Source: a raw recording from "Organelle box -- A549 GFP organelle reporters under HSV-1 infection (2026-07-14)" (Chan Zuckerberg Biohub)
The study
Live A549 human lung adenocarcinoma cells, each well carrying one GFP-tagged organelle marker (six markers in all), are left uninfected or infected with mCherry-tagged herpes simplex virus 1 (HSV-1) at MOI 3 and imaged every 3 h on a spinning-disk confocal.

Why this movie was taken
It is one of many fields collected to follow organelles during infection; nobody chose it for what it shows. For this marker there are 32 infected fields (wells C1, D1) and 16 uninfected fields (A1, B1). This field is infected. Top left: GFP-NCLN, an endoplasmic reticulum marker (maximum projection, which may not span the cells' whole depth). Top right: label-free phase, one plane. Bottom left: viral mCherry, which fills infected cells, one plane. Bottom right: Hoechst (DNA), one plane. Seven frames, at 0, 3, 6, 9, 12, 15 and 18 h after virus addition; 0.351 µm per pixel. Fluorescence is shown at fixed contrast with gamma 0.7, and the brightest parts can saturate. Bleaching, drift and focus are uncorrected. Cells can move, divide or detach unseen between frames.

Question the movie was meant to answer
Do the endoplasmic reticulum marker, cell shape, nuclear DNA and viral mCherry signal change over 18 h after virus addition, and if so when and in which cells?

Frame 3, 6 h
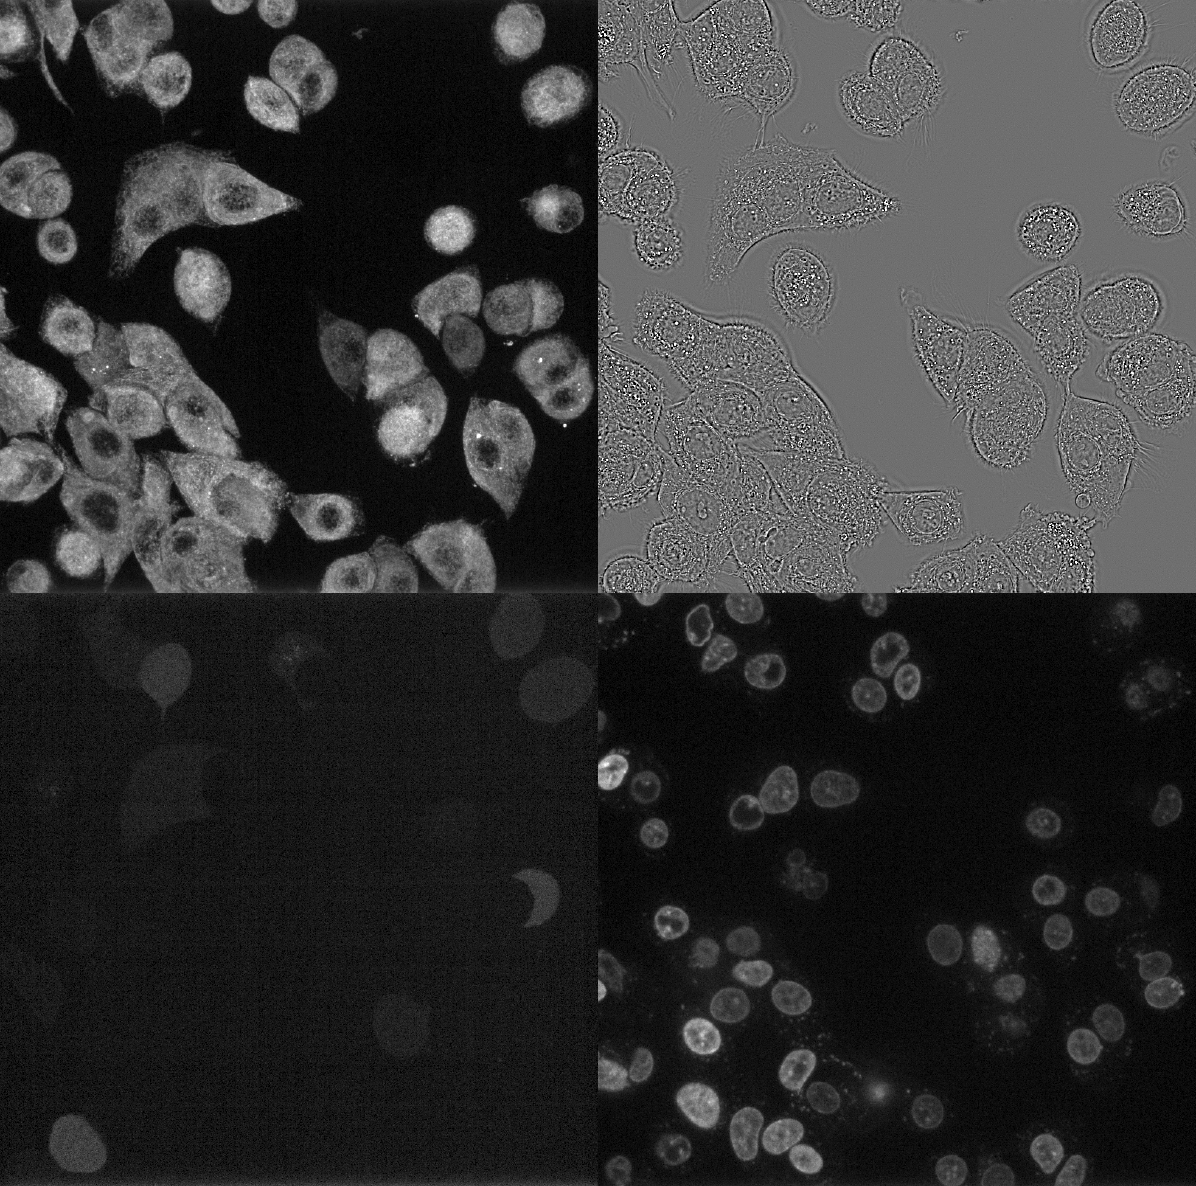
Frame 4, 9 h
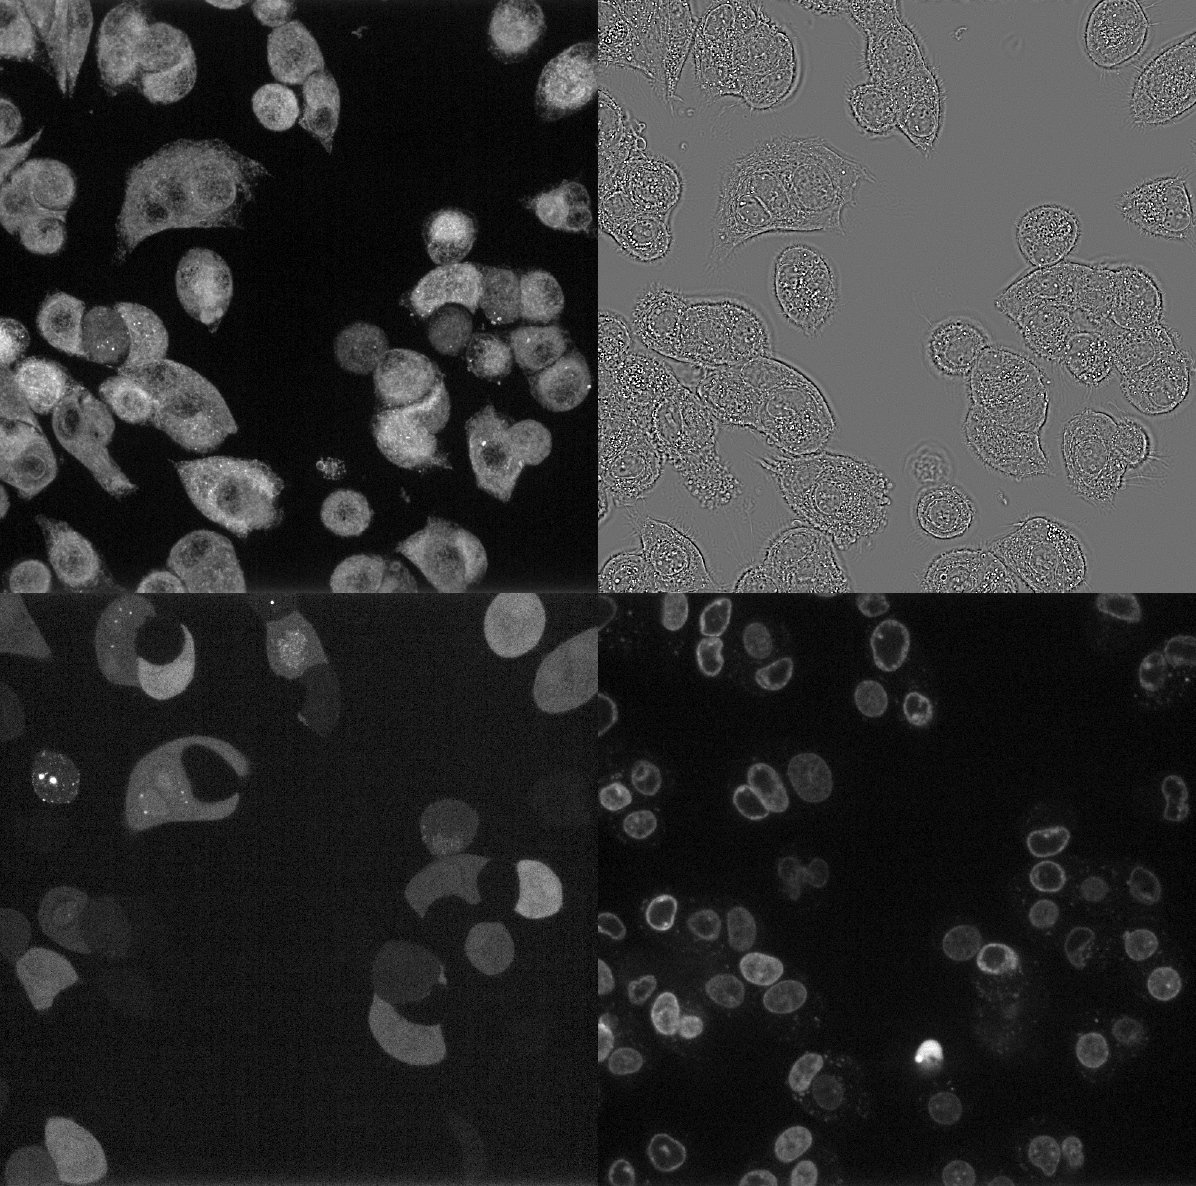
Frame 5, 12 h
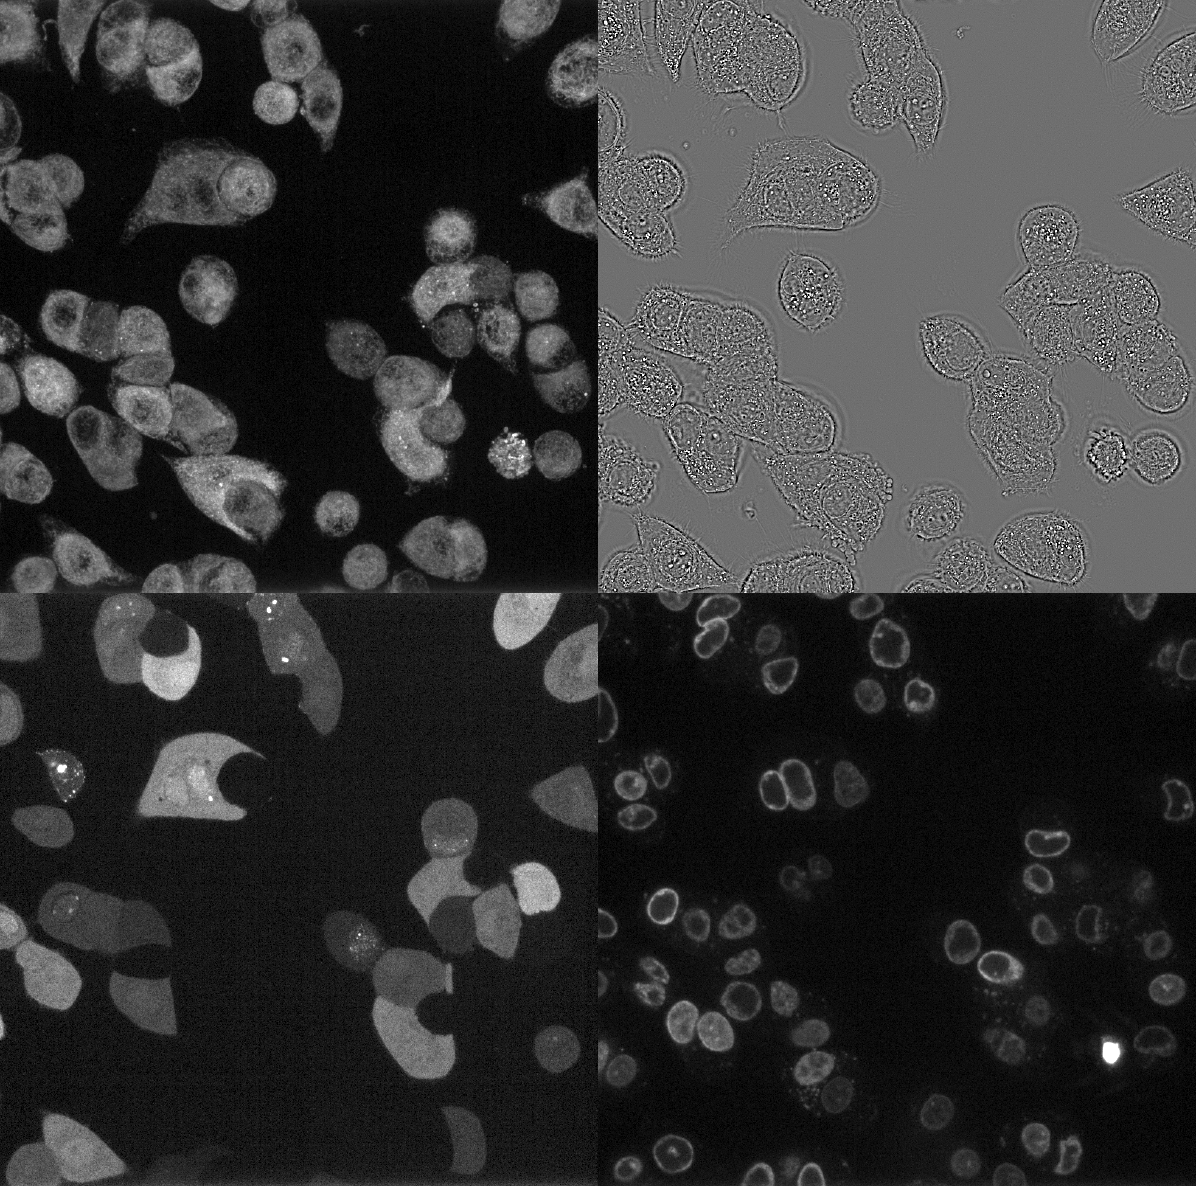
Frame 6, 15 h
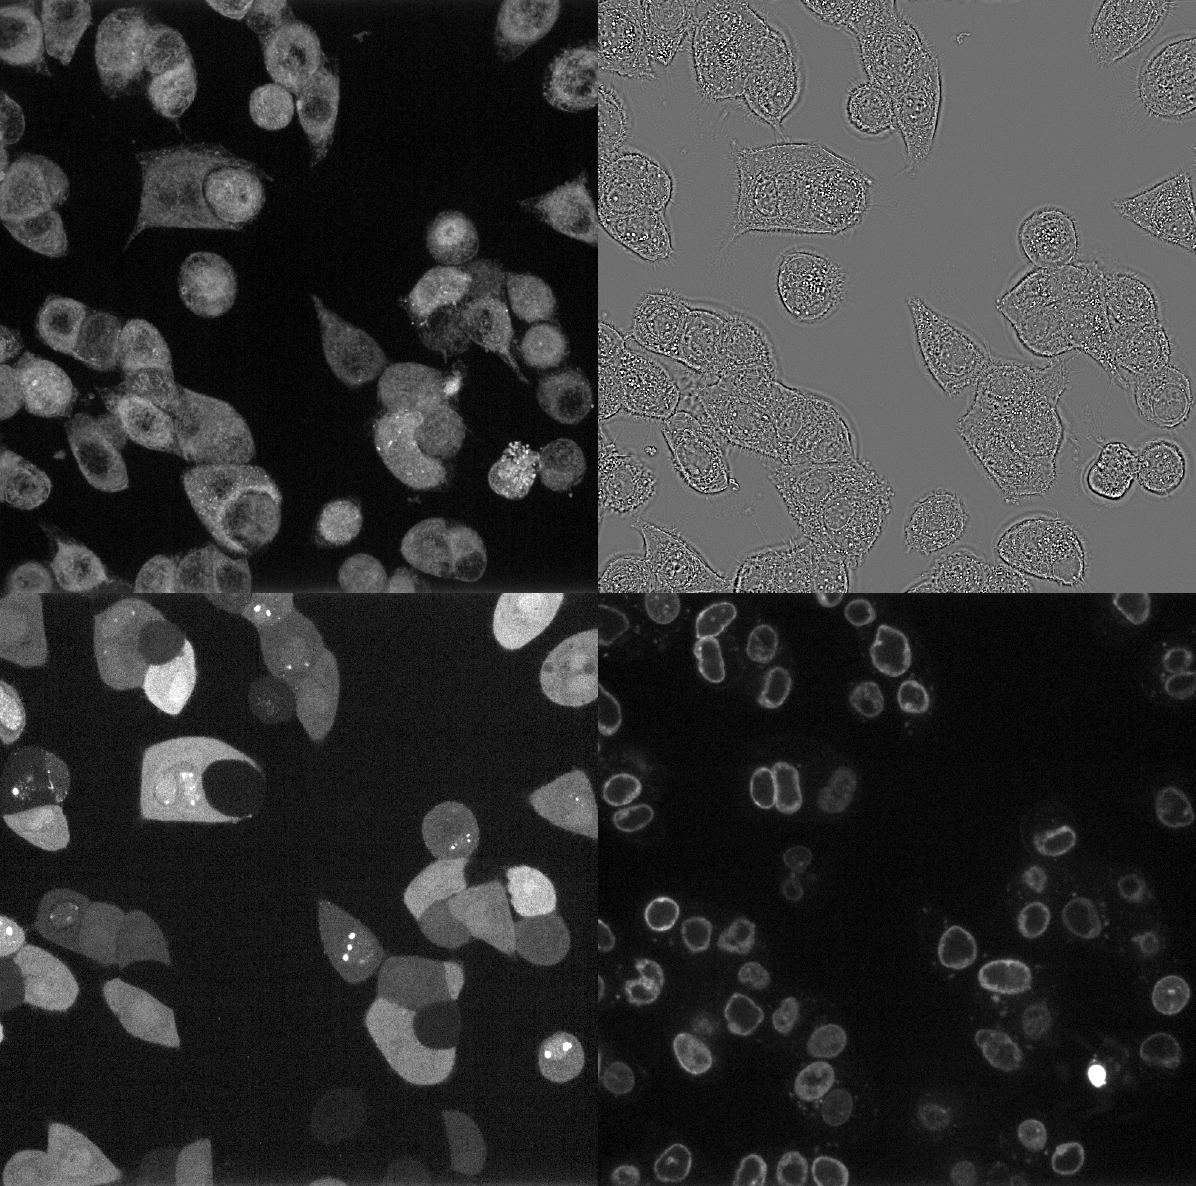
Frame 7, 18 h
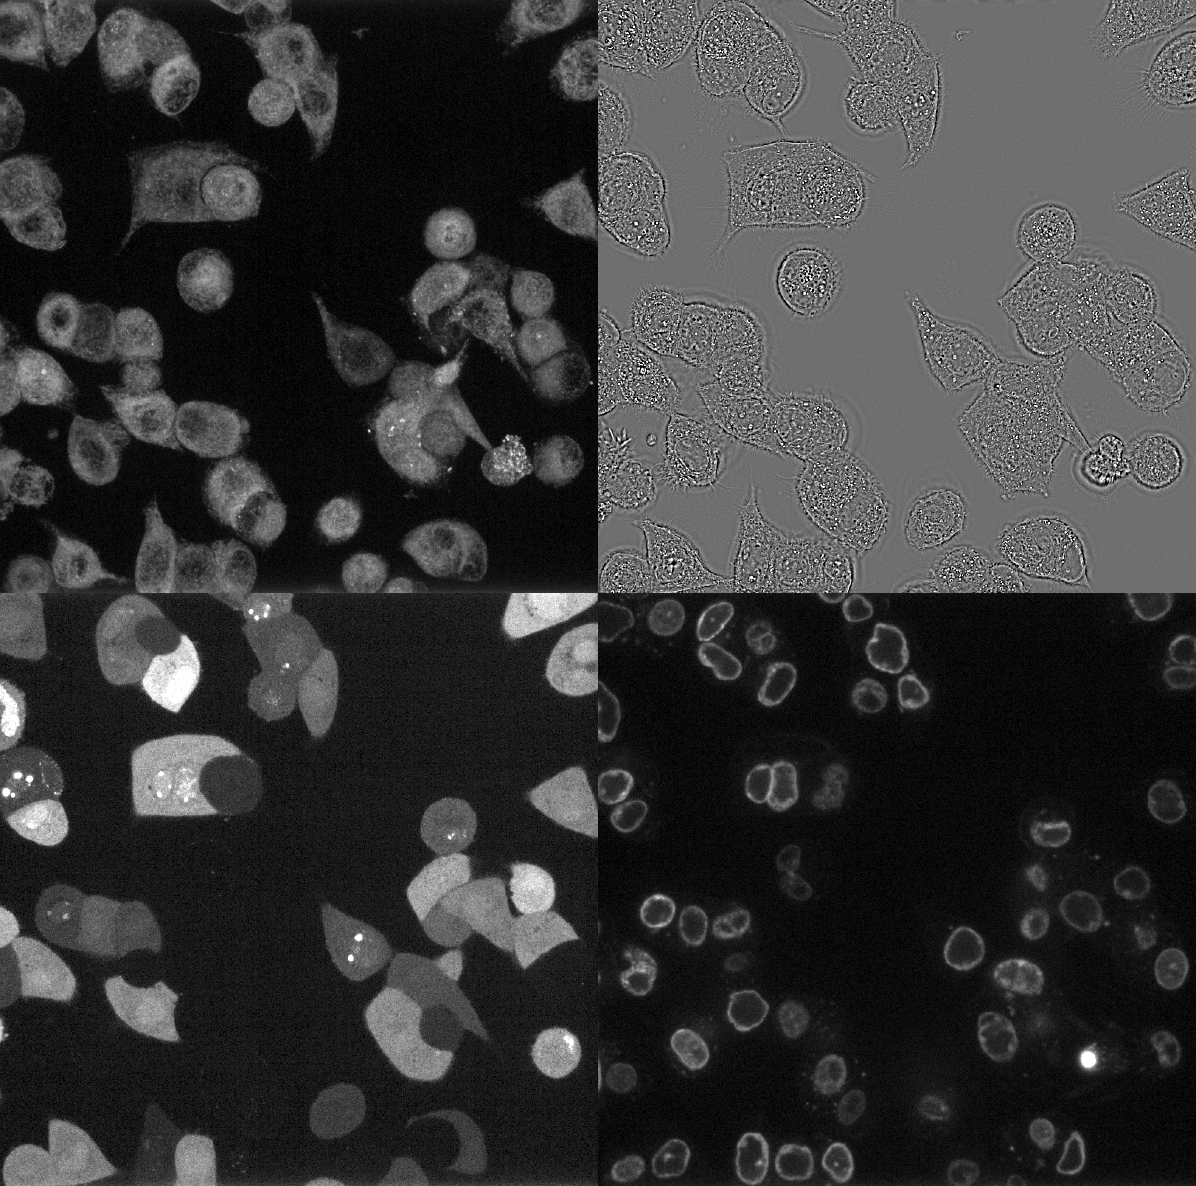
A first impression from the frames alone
As the islands retract, cells repeatedly cup or wrap a rounded neighbour. Seen in frames: several cells become crescents around a round neighbour with smooth, sharp interfaces in both NCLN and mCherry, and the arrangement lasts for hours. The notes report similar wrapping in another infected field and overlap in uninfected cells. Established: epithelial cells can form cell-in-cell structures when adhesion and contractility become unequal between neighbours. Inference: virus-linked retraction may create stiff round cells that softer neighbours spread over or partly engulf. The mCherry-negative pair shows that visible viral expression in the outer cell is not required. Simple overlap is still possible because mCherry is one plane and NCLN is a projection.

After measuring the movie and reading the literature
Herpes-infected cells cup but rarely enclose rounded neighbours
As lung cancer cells in a herpes-infected well shrink and round up, some press into crescents around rounder neighbours for hours, but the three wraps that could be measured (in one image plane) never closed, and whether the virus causes this beyond making cells shrink is untested.

What is missing comes first. A viral effect beyond retraction needs retraction-matched uninfected cells; enclosure needs z-stacks or membrane dye; a tension mechanism needs contractility inhibition. None could be run here.

What is seen: when infected islands pull in, some cells bend into crescents around rounder neighbours. All 4 of 4 named pairs are present. In the mCherry plane the binucleate cell has a sharp indentation about 18-20 um across, filled by a separate cell with its own nucleus and reporter. The lower-island pair has the same look with no clear mCherry and no marginated chromatin in either partner.

The wraps are partial: 0 of 12 measured pair-frames is closed. The binucleate cell covers 254, 194, 202 and 182 degrees from 9 to 18 h; the other two stay between 126 and 200, with one poor fit. Clear loosening is therefore one pair of three. That pair was already curved at 3 h, before mCherry.

To count without labels I scored shuffled NCLN tiles before opening the key. Definite cups: 7 of 24 infected tiles at 12 h, spread over 4 of 4 fields; 0 of 12 at 0 h in the same fields; 1 of 18 uninfected at 12 h. Infected against uninfected alone is not significant (p = 0.11; 0.011 when possible cups are added), tiles are not independent, and rounding partly reveals condition. The uninfected case, a cell dividing in a pocket and staying nested for 18 h, shows that virus is not required. NCLN-covered area falls in 4 of 4 infected fields and rises in 2 of 2 controls, so cupping travels with retraction.

Are brighter cells the cups? Main field 46:20, the other three 51:47 together, with one of four fields reversed. No general rule; two earlier methods, both rejected, disagreed with each other.

Could the imaging create it? The NCLN projection can, by merging stacked cells: it covers more of the ring than mCherry in 12 of 12 fits. The three mCherry-positive pairs also show the indentation in one plane, which projection cannot create. The mCherry-negative pair and the NCLN tile counts lack that protection. Three-hour frames hide intermediate movements.

The simplest account, inferred, is differential rounding in still-adherent clumps. The record is silent and has no paper. The nearest paper opened, PMC5505699, already shows partial and complete cell-in-cell structures driven by rounding; only the HSV-1 setting is left as new.

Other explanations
1. True entosis or engulfment in progress (about 10%). For: 254-degree wrap at 9 h. Against: 0 of 12 pair-frames closed, later opening in the widest case. Enclosure above or below the plane is untested.
2. Vertical overlap only (about 12% as a full explanation, probably contributing). For: NCLN projection fills 256-360 degrees of the ring, more than the mCherry arc (126-254) in 12 of 12 fits, though other touching cells also fill that ring. Against: indented edges in single mCherry planes for 3 pairs. The mCherry-negative pair rests on the NCLN projection, the single phase plane and nuclei, so overlap is least excluded there.
3. Ordinary or mitotic rounding among neighbours. Seen in control A_1_6, so a background. About 5% as the whole account.
4. Advanced viral expression softens the outer cell. Bright-concave to bright-convex contact segments: main 46:20, C_1_14 17:12, D_1_15 15:9, D_1_2 19:26; three other fields 51:47. 3 of 4 fields lean one way, 1 of 4 the other: no general rule shown, and a weak one not excluded.
5. Display, drift or focus artefact (about 3%). Channels agree over several frames; sampled interiors unsaturated.

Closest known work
Nearest opened: PMC5505699 (passages read), mitotic entosis in adherent human bronchial epithelial cells, with partially and completely formed cell-in-cell structures dependent on junctions, RhoA and ROCK. Same: round cell partly wrapped by an adherent neighbour. Differs: no virus, and complete internalisation occurs. Left as new: only the setting, partial cupping in HSV-1-infected A549 clumps.
PMC9102690 (passages read): entosis review; stiffer cells invade softer ones; matrix detachment and mitosis as triggers. No viral case in the passages read.
PMC8534218 (passages read): cites EBV in-cell infection between B cells and epithelial cells; different virus, cells and full enclosure.
PMC6249643 (passages read): live HSV-1 cytopathic effect in HeLa from 8-10 h; no neighbour wrapping in the passages read.
PMC9257086, PMC10066035 (abstracts only): squeezing-out or extrusion of infected epithelial cells; different geometry.
Four searches for cell-in-cell, engulfment or cannibalism with viral infection returned no HSV-1 cupping report among the first hits.

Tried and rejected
Automated watershed interface scoring rejected: took nuclei and puncta for cells and missed the evident binucleate pair at 9 h. Its output ran mostly bright-convex (against rival 4).
First contour-curvature version rejected: free edges nearly flat or mixed (median k -0.001 to 0.006) with noisy fragments; its contacts leaned bright-concave in 4 of 4 fields (0.49-0.54 against 0.35-0.37).
Stricter version passed its free-edge control (convex to concave 239:29, 185:43, 158:26, 58:12), but some contact segments are not true interfaces and frames repeat the same cells.
Shuffled tiles: condition is partly guessable because infected cells look round; I had seen the whole fields earlier; some tiles are nearly empty; 12 tiles were only 'possible'. With those added: 14/24 infected, 3/12 at 0 h, 3/18 uninfected.

